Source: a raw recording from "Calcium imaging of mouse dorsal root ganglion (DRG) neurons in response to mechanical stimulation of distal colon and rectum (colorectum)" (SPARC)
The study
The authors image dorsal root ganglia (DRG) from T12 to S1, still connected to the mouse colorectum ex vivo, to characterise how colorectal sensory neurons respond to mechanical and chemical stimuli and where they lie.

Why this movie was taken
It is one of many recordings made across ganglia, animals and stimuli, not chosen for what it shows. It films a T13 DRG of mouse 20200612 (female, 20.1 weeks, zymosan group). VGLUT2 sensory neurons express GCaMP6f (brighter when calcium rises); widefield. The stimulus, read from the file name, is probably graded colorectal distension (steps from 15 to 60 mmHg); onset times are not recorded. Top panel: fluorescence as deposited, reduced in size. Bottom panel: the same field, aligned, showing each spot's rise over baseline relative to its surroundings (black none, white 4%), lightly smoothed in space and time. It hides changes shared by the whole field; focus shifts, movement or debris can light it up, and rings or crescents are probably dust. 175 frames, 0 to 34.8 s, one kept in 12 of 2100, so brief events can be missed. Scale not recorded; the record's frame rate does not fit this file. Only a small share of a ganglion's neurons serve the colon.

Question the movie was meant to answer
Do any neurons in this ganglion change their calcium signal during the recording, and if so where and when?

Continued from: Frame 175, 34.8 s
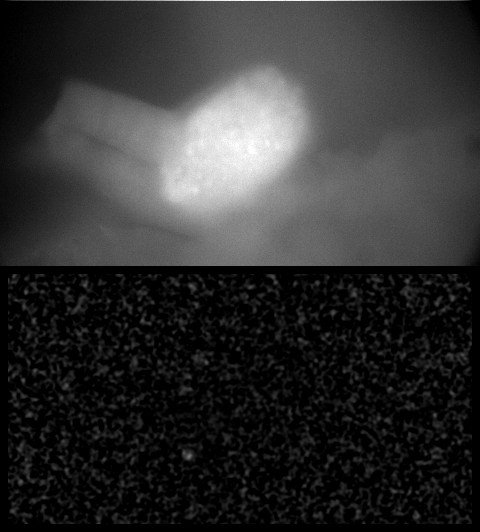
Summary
T13 sensory neurons carry signals from peripheral tissue, including probably the colon in a few cells, toward the spinal cord. When spikes invade a soma, voltage-gated channels admit calcium and GCaMP6f brightens; pumps and exchangers then clear it. Most of the ganglion stayed quiet for 34.8 s. It was pulled sideways four times, at about 6.8 to 11.2, 13.4 to 17.6, 19.6 to 24.2 and 26.0 to 30.6 s, each time further (about a tenth, a sixth, a quarter and two fifths of a soma's width), and recoiled between. These were probably the four distension steps, transmitted through the nerve. The crescents are fixed dust, and a dark patch near 19.4 s was a passing shadow.

A far-margin neuron was already active at 0.0 s and fell silent by 6.8 s, before the first pull. A mid-ganglion neuron rose from about 22.4 s, peaked near 23.4 s, faded by 26.6 s and fired weakly again near 28, 32 and 33 s. A marginal neuron rose weakly near 26, 30 and 31 s, and a band-side neuron from about 33 s to the end.

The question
Yes, at least one neuron changed its calcium, and probably four did. The mid-ganglion cell is the clearest: a soma-sized rise of about 3%, growing while the tissue was still and keeping its place when the tissue moved. The far-margin cell is supported by a second active period in another recording. The band-side rise is clear but cut off, and the marginal one is the weakest. None follows the probable distension steps closely. Only the mid-ganglion cell rose mainly within one, nearly three seconds into the third, and its site also lights up in a shear recording. Onset times are inferred from movement, not recorded. Silence elsewhere does not exclude weak, deep, brief or field-wide responses.

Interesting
1. The mid-ganglion neuron fired late in the third probable step, and a spot within a soma's width rose at the same time in another distension recording. It could be a high-threshold colonic afferent or a cell that fires spontaneously. Confidence is moderate that it fired, low that stretch drove it. Repeated distensions with a pressure record, against equal unstimulated periods, would separate these.

2. The ganglion's displacement may be a built-in record of gut pressure. Four growing holds of about 4 to 5 s, with the same timing in a second distension recording, match 5 s steps of 15, 30, 45 and 60 mmHg used in this kind of preparation [PMC6513768]. Confidence is fairly high. Recording pressure alongside, and slackening the nerve, would test it.

3. Activity before the first step and after the last suggests ongoing firing in T13 neurons. Zymosan sensitisation, dissection injury or normal irregular firing could cause it. The activity is likely, its cause unknown. Longer unstimulated recordings in saline and zymosan mice, then blocking the nerve, would show where the spikes arise.

